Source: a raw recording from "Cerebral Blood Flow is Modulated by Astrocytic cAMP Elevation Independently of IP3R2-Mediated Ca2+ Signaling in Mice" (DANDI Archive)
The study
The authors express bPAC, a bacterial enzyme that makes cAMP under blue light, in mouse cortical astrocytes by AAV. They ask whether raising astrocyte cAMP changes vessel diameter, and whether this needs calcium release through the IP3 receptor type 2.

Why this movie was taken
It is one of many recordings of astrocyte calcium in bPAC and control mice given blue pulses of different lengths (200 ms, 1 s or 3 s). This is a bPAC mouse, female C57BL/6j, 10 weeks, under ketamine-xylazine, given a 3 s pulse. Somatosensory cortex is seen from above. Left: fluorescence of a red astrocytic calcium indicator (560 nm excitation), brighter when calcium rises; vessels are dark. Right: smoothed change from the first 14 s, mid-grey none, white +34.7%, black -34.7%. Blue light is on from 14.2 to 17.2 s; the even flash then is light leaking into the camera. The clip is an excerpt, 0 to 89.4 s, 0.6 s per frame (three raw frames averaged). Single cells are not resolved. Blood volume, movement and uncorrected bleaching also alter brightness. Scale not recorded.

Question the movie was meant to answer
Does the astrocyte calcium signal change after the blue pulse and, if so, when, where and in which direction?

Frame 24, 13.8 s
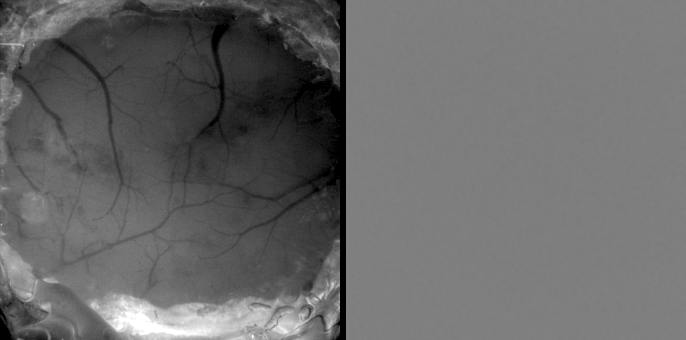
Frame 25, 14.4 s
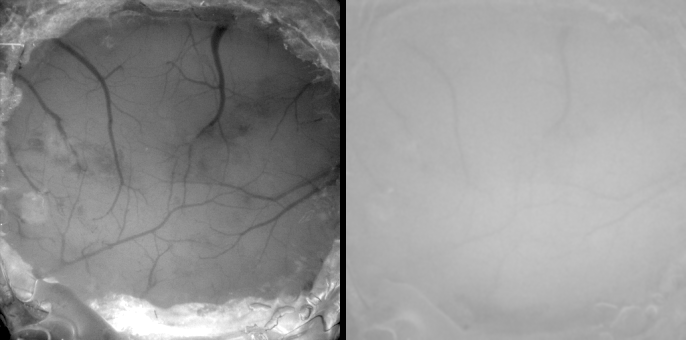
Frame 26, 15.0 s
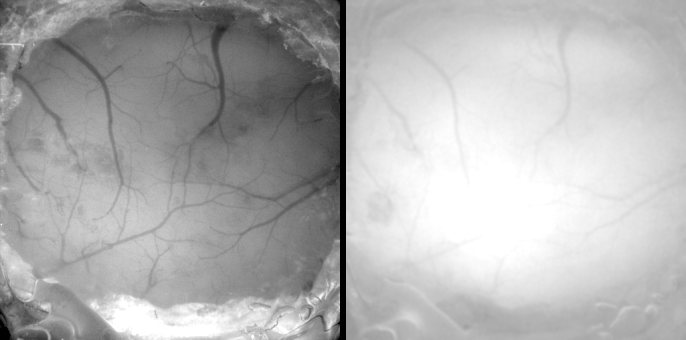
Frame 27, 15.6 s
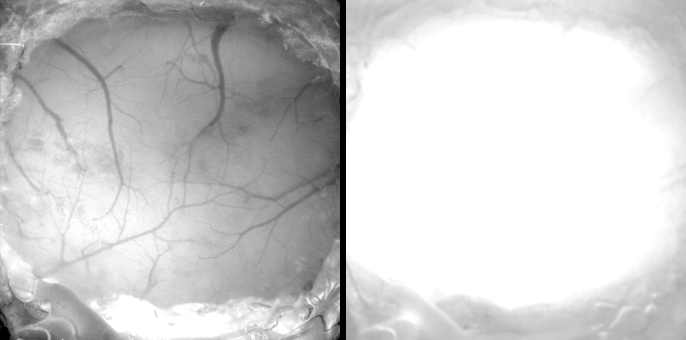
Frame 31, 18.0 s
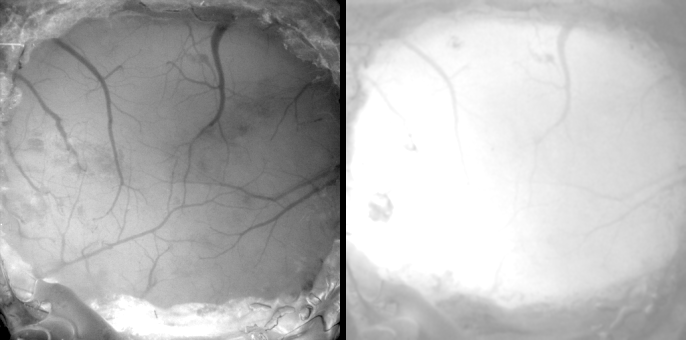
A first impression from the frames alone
Astrocyte signal climbs within about 0.8 s of light-on, broadly and without a front. Seen: at 14.4 s only a near-even step is present, in cortex and margins alike. By 15.0 s the exposed cortex has brightened far more than the margins, and by 15.6 s nearly all of it exceeds the display ceiling. Notes put the leak-subtracted peak near 16.2 s. Knowledge: cAMP is usually treated as a slow modulator of astrocyte calcium, while Gq/IP3 is the usual trigger, so a population-wide rise this soon is unexpectedly fast. Inference: IP3 receptors may be poised so that PKA or Epac sensitisation is enough, or cAMP may open a faster entry path. Direct indicator photoactivation is less likely, because the notes report no climb in controls at 0.2 and 1 s and a 0.2 s pulse in this mouse that kept rising in the dark.

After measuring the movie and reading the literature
Light-made cAMP quickly raises mouse astrocyte calcium signal
In four of four recordings from three mice whose astrocytes carried a light-driven cAMP enzyme, the calcium signal across the measurable cortex was rising within about 1.2 seconds of blue light and peaked at two to three seconds, whereas two of two control recordings with shorter pulses showed only the flash.

The question is whether astrocyte calcium climbs soon after a light-driven cAMP enzyme is switched on, or whether the camera only sees the blue light. Tests that would settle cause (a 3 s control, a cAMP sensor, knockouts, inhibitors) could not be run.

The climb is real, in 4 of 4 bPAC movies from 3 mice and 0 of 2 controls. In the main movie the light first adds a step, +16% in central cortex; cortex then reaches 32%, 52% and 57%, while a corner outside cortex stays almost flat. Corners lose at light-off what they gained at light-on, so leak is a step. The best test is the same mouse given 0.2 s of light: leak fills one frame, then cortex grows in darkness from 15% to 53%. Controls return to baseline once the light is off.

Timing is less certain than the first reader suggested. The rise is present in the frame covering 15.0-15.6 s, so within about 1.2-1.4 s. Onset is plausibly 0.2-0.9 s, but frame averaging makes it model-dependent and a 1-4% rise may hide in the first lit frame. Averaging cannot have produced the rise itself. No travelling front is visible: half-rise times differ by only about 0.2-0.3 s. They are shortest near the brightest blue light, but position in the window predicts them about as well, and expression and optical scatter are not separable from light dose.

One result goes against a simple light-dose account: in this mouse the 3 s pulse gave a smaller rise than 0.2 s in all 503 comparable blocks. Saturation, fatigue or a different baseline might explain it; pulse order was not established.

Indicator photoswitching is a known hazard, but it decays within about a second instead of growing for two in the dark. It could contribute at 3 s. I put about 75% on a bPAC-dependent calcium rise in these three mice. That cAMP acts within the same astrocytes, through IP3 receptors, PKA, Epac or calcium entry, is untested, so the reader's mechanism is only partly supported.

The source paper (PMC12260423, identified) could not be read; its title makes it likely that the rise is plotted. The nearest paper opened, PMC8019746, shows rapid, saturating Gq-driven calcium in cortical astrocytes. What remains is the cAMP trigger and short delay, unless the source already reports them. Olfactory-bulb astrocytes, where beta receptors raise cAMP without calcium, count against a general rule.

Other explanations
1) Ramping camera leak: about 1%. Against: equal corner on- and off-steps; 0.2 s response grows without light.
2) Photoswitching of the red indicator as main cause: about 5%. For: mApple-type indicators brighten after blue light. Against: the R-GECO1 effect decays with half-lives 0.56-0.94 s, not a two-second rise in the dark; 2 of 2 controls show no residue; 3 s gave less than 0.2 s. A small part at 3 s cannot be excluded without a 3 s control; control indicator is not named.
3) Startle or visual response to the light: about 5%. Against: anaesthetised; 2 of 2 controls lack it. For: related work found control vessels dilating to a 3 s blue LED (PMC10487464).
4) Blood volume, movement, focus: about 2%. Shift at most 0.3 px; a 34-48% median rise is too large for haemodynamics (established knowledge).
5) The red sensor reports cAMP (Pink Flamindo is used in related work): about 4%. Record says 'astrocytic_calcium_indicator', subject 'Ca4'.
6) Calcium driven indirectly by released messengers or neurons: about 15%, overlapping the main account; cells are not resolved, so not separable.

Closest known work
Nearest opened: PMC8019746, Opto-alpha1AR (Gq) in mouse cortical astrocytes: brief blue light gives rapid calcium rises, 1 s already saturates, onset-to-peak 4.85 s. Same: fast, saturating optogenetic astrocyte calcium. Differs: Gq, two-photon. Left as new relative to it: the trigger is a cAMP enzyme, and the peak comes 2-3 s after light-on.
PMC12260423 (source; attempted, unreadable): these recordings; probably reports the rise, so little may be left as new.
PMC6981284 (opened): noradrenaline-evoked astrocyte calcium peaks at 7.0 s, cAMP at 41.9 s; endogenous route, not calcium driven by cAMP.
PMC5544736 (opened): bPAC with Pink Flamindo in HeLa cells, rapid cAMP rise growing with light duration; unlike here, where 3 s gave less than 0.2 s (different readout).
PMC4298566 (opened): bPAC sperm, 200 ms pulse raises beat frequency within 10 s, dose-dependent.
PMC13355343 (opened): olfactory-bulb astrocytes; beta receptors raise cAMP only, calcium drives cAMP. This counts against cAMP generally triggering astrocyte calcium.
PMC12554215 (opened, a check, keyword passages): red-light PAC in cortical astrocytes; no measured calcium found in them.
PMC10487464 (opened): Optoalpha1AR and blood flow; controls dilate to LED.
PMC3586699, PMC4846379 (opened): photoswitching of red indicators.
PMC10435232 (opened): PACs in zebrafish; its abstract says long latencies, the opposite tempo, but for locomotion.

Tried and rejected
Ramping leak: corner steps equal. Saturation making the shape: rise persists in unclipped blocks. Motion or duplicates: none. Travelling front: not seen.
Claims withdrawn or narrowed: 'similar peak at 0.2 s and 3 s' - wrong, 3 s smaller in 503 of 503 common blocks. 'Onset 0.4-0.9 s' - widened to 0.2-0.9 s because the averaging simulation shows model dependence and the first lit frame may hide 1-4%. 'Local light dose sets the delay' - reduced to a correlation: distance from window centre does about as well (0.95 vs 0.84 in the main movie) and the male is weak (-0.26).
AVERAGING AND DISPLAY: 0.6 s averaging blurs onset but cannot create a 34-48% rise; no z-projection is described; 89 s excerpt includes the full rise; widefield scatter could create or smooth spatial grading; 8-bit clipping removed the brightest blocks, so spatial statements exclude them.
A check's fit crashed and was redone. Ten searches used, an eleventh refused.

